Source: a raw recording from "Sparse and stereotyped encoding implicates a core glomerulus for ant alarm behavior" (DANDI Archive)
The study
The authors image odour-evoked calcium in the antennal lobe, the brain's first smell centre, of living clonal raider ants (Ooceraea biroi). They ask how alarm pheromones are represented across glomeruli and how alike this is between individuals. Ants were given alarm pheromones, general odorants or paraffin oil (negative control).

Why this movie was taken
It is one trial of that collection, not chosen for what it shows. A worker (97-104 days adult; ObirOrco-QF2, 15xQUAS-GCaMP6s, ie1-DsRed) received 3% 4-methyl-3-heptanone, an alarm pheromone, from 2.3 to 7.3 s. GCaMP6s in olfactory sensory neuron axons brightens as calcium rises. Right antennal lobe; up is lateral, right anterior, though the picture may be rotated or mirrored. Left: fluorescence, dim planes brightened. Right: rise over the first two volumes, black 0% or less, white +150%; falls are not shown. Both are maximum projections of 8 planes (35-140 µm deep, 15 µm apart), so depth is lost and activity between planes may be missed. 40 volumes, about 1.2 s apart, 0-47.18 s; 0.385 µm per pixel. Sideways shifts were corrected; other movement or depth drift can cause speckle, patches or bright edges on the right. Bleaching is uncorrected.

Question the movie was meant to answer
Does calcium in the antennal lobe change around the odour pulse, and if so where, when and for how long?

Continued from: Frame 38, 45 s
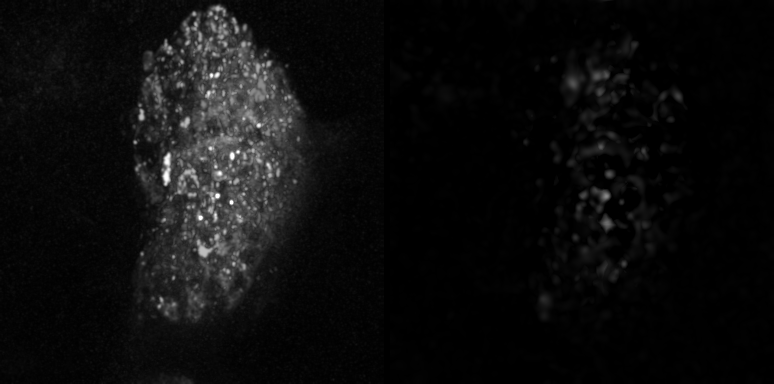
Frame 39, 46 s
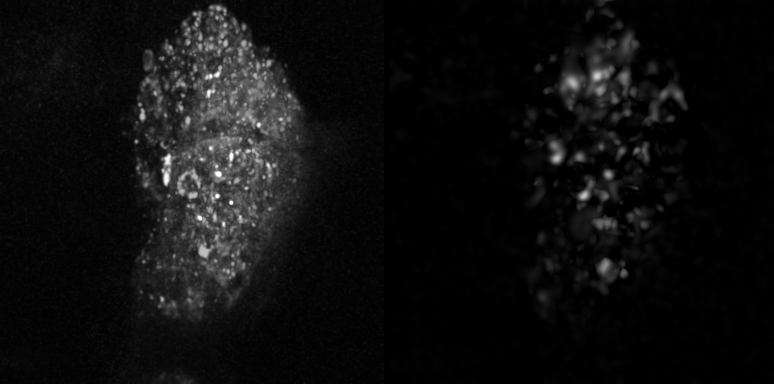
The brain probably slips back toward a displaced position like that at 44 s, so apparent calcium rises return across many sensory-axon sites within one volume, almost 39 s after the odour ended. The lateral patch, posterior-margin site, hooked anterior edge and rounded medial patch all reappear in their former places, while the ring-shaped structure closes in the fluorescence and a crescent brightens at its medial edge. Spontaneous firing could fill terminals this fast, but would hardly restore the same sites and close a resting outline.

The smooth rise at the posterior side of the lateral patch behaves differently. It reaches about 90%, well above the 55% it had at 44 s, and is now a compact bright site, so sensory axons there are probably gaining calcium spontaneously or in some late reaction. Losses accompany the other gains: the curved band across the middle vanishes, and the compact middle rise breaks into an irregular row, as expected if different neuropil enters the planes. The anterior site stays weak, near 25%, although most position-linked sites are back. Its large rise after the pulse and slow fall therefore stand out as the best evidence for a response to 4-methyl-3-heptanone.

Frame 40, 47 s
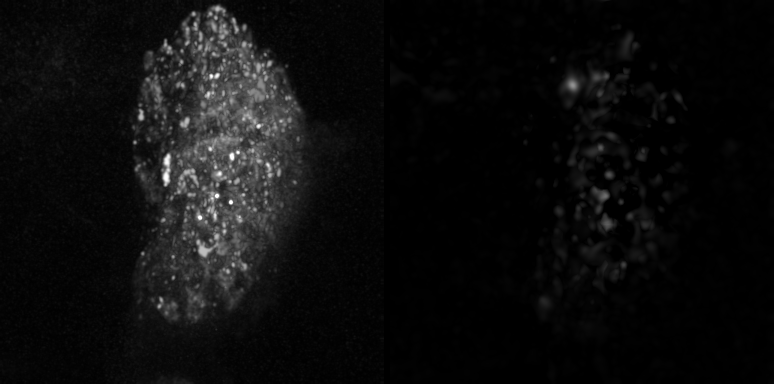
The brain probably slips once more to the position seen at 45 s, so the apparent calcium rises collapse across most sensory-axon sites within one volume, 40 s after the odour ended. The posterior-margin site and rounded medial patch vanish, and the hooked anterior edge thins. In the fluorescence, the ring-shaped structure opens into an arch, which calcium clearance alone would not readily cause. The faint curved band across the middle returns, and the irregular middle row becomes compact again. The compact site at the posterior side of the lateral patch stays bright at nearly 70%. It was 40% at the same position at 45 s and about 15% or less in similar volumes at 24 and 33 s, so a late local calcium rise is more likely than displacement there.

The trial ends in an excursion, so the dark map does not prove recovery of the whole lobe. The anterior site and the pair lateral to it are near baseline here. Compared only between matching positions, they rose during or just after the pulse and decayed over some 20 s or more, unlike the rest of the lobe. That is probably a sparse response to 4-methyl-3-heptanone, with an uncertain size and time course. Paraffin oil trials would show whether the pheromone itself is needed.

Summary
Olfactory sensory neurons in the antenna send axons to the antennal lobe, where axons sharing a receptor generally converge on one glomerulus. Odour-driven spikes let calcium into their terminals, and GCaMP6s reports this input but not the lobe's output.

At 0 s the axons showed patchy resting fluorescence. Weak, widespread rises began near valve opening and fit tissue drift. From 5-6 s, during the pulse (2.3-7.3 s), a compact anterior site toward the medial end and a pair of small sites lateral to it brightened. They kept rising at 8 s while most of the lobe dimmed, and peaked near 10 s. Many other sites also rose to a plateau that did not decay until about 22 s.

From 23 s most rises repeatedly collapsed and returned within one or two volumes. They nearly vanished at 28 s, were back by 39 s and were weak again at 47 s. A ring-shaped resting structure opened and closed alongside them, so the brain was probably moving between recurring depths or tilts. The anterior site and the pair came back weaker over successive returns.

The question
Probably yes: calcium rises around the pulse, but at only a few sites. The anterior site started to rise 2-3 s into the pulse, reached about 150%, the top of the map, near 10 s, and fell to half by about 25 s. In volumes with matching resting anatomy at 13, 23, 31 and 36 s it was about 105, 55, 25 and 15%, while the crescent beside the ring-shaped structure fell only from about 90 to 65%. The pair lateral to it peaked at about 75-85% and fell to half by about 20-22 s. Overall bleaching, near 13%, is too small to explain this. The same places responded to this odour in another trial on the same ant, and few responding glomeruli is what was reported for 4-methyl-3-heptanone in older workers of this species (PMC11265976).

The widespread rises at 15 and 39 s fit displacement better than sensory drive. The dark maps at 28 and 47 s do not prove recovery across the lobe, because falls are hidden. The size and duration of the response remain uncertain, since movement changes the signal at every site and weak responses may be missed.

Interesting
First, the likely response decays over tens of seconds, far longer than GCaMP6s unbinding. Odour clinging to the antenna, or sensory neurons that keep firing, could do this. I am fairly confident of the slow decay, but not of its cause. Antennal recordings and a measured odour profile would separate the two.

Second, the brain seems to revisit a few positions, with most jumps after 23 s. Gut or muscle movement could cause this, perhaps increased by alarm arousal. I am fairly confident of the movement, but not of its cause or any odour link. Filming the body during pheromone and paraffin oil trials, with faster imaging of a calcium-insensitive marker, would test it.

Third, a compact site at the posterior side of the lateral patch brightens late, from 44 s. At one position it was about 15% or less at 24 and 33 s, 40% at 45 s and nearly 70% at 47 s, so movement alone is a poor explanation. Spontaneous firing of axons sharing a receptor is a reasonable guess. A middle site that appeared at 18-19 s and then faded may be similar, with lower confidence. Long odour-free recordings, with and without blocked spikes, would test this.

